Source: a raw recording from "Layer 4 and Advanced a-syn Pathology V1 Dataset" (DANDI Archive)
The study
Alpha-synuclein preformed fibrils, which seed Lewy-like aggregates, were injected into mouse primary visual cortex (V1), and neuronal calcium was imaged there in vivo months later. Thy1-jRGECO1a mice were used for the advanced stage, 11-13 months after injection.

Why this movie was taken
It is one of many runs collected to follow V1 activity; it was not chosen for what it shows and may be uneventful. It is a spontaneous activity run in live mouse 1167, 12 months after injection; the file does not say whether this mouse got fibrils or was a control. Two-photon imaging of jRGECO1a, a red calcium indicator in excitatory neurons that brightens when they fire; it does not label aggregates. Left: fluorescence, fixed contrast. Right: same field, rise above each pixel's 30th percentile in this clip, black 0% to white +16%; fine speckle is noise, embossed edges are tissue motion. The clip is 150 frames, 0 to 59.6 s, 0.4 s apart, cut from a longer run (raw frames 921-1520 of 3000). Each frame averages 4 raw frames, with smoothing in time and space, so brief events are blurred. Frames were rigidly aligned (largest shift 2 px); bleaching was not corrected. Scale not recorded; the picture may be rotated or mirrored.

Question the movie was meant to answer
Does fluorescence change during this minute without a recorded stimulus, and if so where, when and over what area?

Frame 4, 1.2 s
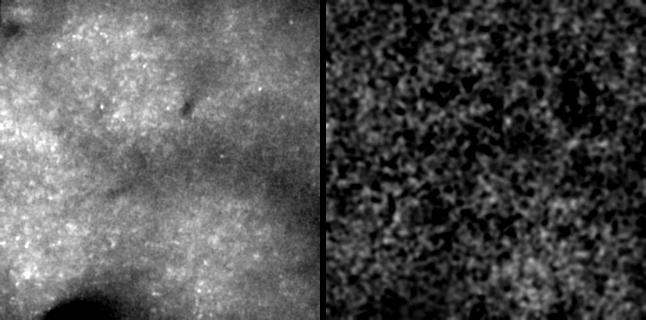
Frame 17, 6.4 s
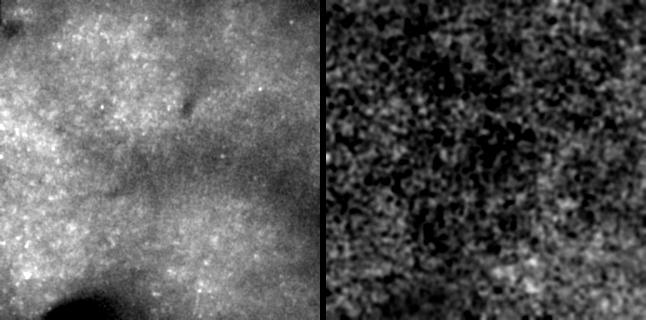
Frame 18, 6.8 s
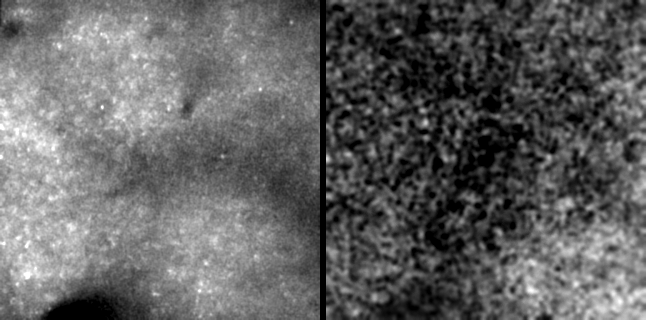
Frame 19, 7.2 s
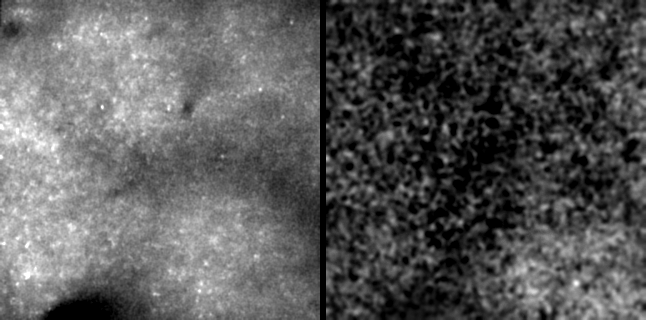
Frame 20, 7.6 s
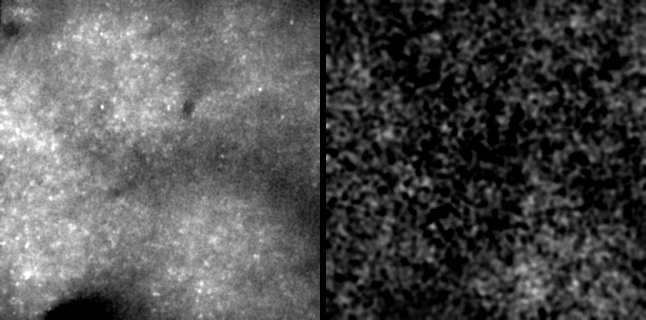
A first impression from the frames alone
One brief, graded neuropil rise centred on a corner, with no resolved active cell. Seen: at 6.8 s the corner neuropil jumps about 9% above its 6.0 s level. The rise fades with distance across the field and is gone by 7.6 s. The pattern of bright points and vessel shadows does not visibly change. Established: jRGECO1a in Thy1 mice loses half its signal within about 0.1 to 0.2 s of firing (PMC6181368), so this course suits a short shared burst, and bleaching or slow drift does not fit. Inference: the gradient suggests that the most active neurons, or the axons feeding them, lie outside the field or out of focus. A travelling front is possible, but averaging four raw frames and smoothing in time would hide it.

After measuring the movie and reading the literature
A brief glow at one field edge
Once in a minute, for under a second, one edge of a patch of mouse visual cortex glowed about 10% brighter without any single nerve cell standing out, most likely a brief shared burst in nearby nerve fibres, though its source was not seen.

What cannot be tested here comes first: the file has no calcium-insensitive channel, electrical trace, behaviour, depth, scale or treatment group. Cause and source are therefore inferred.

What is seen is one event in one minute. At 6.8 s the lower right corner and right edge brighten and are back near baseline by 7.6 s. The rise is about 10% at the edge, halves within 70-80 px, climbs steadily to the edge and is about 1% across the far side. It is ten times the block's noise. A weaker rise at 20.0 s peaks at the same corner. No cell-sized spot exceeds quiet frames.

Could processing have made it? Averaging four frames and the 1-2-1 smoothing can broaden and weaken an event, and hide a front, but cannot create one; undoing the stated smoothing leaves one 0.4 s bin (17.9, 2.3, 0.3%). Whole-frame alignment cannot make a gradient 100 px wide, and the rise spans far more than the last columns. Excerpting limits the count: only 600 of 3000 raw frames were seen. The percentile baseline was not used for the flanking-frame measures.

A flash would light whole rows, not one side of all rows. Tissue movement is the main rival. A 0.2 px shift coincides, which counts against me, but nearly half of all frames move as much without brightening. The fine pattern in the corner does not change, in a test that detects a 10% replacement every time. Very small axial movement remains possible.

I read it as a brief shared burst in labelled excitatory processes at or beyond the edge, about 80%. The brevity fits the indicator's 110-180 ms half-decay. Fine structure does not brighten in proportion (2.3 SD), which suggests haze, but that test proved unspecific: of eight events elsewhere two scaled, three did not and three were unclear. Depth is not claimed.

Repetition is not established. All five other movies contain larger rises, but equally frequent downward swings, so I withdraw any repeat rate. The strict form barely exceeds its mirror control in three of five. Most large rises in the other mice were also slower, against a common form. Centroid times show no front, but lags below about 0.2 s would be missed.

The nearest paper opened describes V1 neuropil signals coherent over 200 um; another ties such signals to population activity. Neither shows a single edge-centred event. What is left as new is this one instance. Nothing links it to synuclein, and no source paper was found.

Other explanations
1. Axial or tilting tissue motion, about 9%. For: a small coincident y displacement of about 0.2 px, which could also be a twitch with real activity. Against: 68 of 144 frames counted (the event's own included) have deflections at least as large, with mean corner change -0.12% away from the event; a 1 px y shift predicts 0.04%; corner fine pattern unchanged in a test that detects 10% replacement with power 1.00 and 5% with 0.75. In-plane motion is excluded; a very small axial motion is not.
2. Stray light, laser or detector change, under 3%. A point scanner would show whole rows or the whole frame; here all rows share a left-right gradient with little change at the far side. The black area is clipped at the display floor, so it is not a valid control.
3. Averaging, smoothing, alignment or excerpting, under 2%: see full report.
4. Bleaching or slow drift: excluded by the time course.
5. Travelling front: neither supported nor excluded. Centroids 6.87, 6.89, 6.81 s at 0-40, 40-80, 80-120 px; temporal-noise SD 0.07, 0.12, 0.29 s.
6. Epileptiform or synuclein-related discharge, about 3%: group unknown, event small, no electrical record. Untested.
Remainder: unknown.

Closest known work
Nearest: PMC5519560 (opened), mouse V1 layer 2/3 neuropil modulations coherent over at least 200 um and falling off gently; it cites Kerr 2005 for spontaneous neuropil signals tracking the ECoG. Same: diffuse shared V1 neuropil signal, graded with distance. Differs: OGB/GCaMP6s, correlations during gratings, no single edge-centred event; scale here is unrecorded so the fall-off cannot be compared. PMC9950142 (opened): neuropil of excitatory neurons in Thy1-GCaMP6f mice follows LFP and presumably includes apical dendrites of deep cells; S1, anaesthetized. PMC6181368 (opened): the indicator mice; decay and lysosomal background. PMC5550430 (opened): brief local V1 interictal standing waves under picrotoxin, but orders of magnitude above normal visual responses. PMC8643497 (opened): fibril-injected mice, raised spontaneous activity and whisking-linked synchrony in S1 cells; no neuropil patches. PMC8632658 (opened): averaged S1 signals; no match. Left as new: only this single instance, an isolated steep event in a quiet field.

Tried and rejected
Event census as evidence of repetition: rejected after the mirror control found as many downward swings. Front timing: no ordered lag, weak limits. Motion tracking, whole, quadrant and corner: small coincident shift, not predictive. Vessel-shadow test on the right edge: F 370-524, dF 28-53, inconclusive. Black area as light control: clipped. Field match with rec_16238543: high-pass peak 0.06, lag disagrees with low-pass. Gain per frame in the corner: confounded by drift, not used. Haze test: kept only as weak evidence.

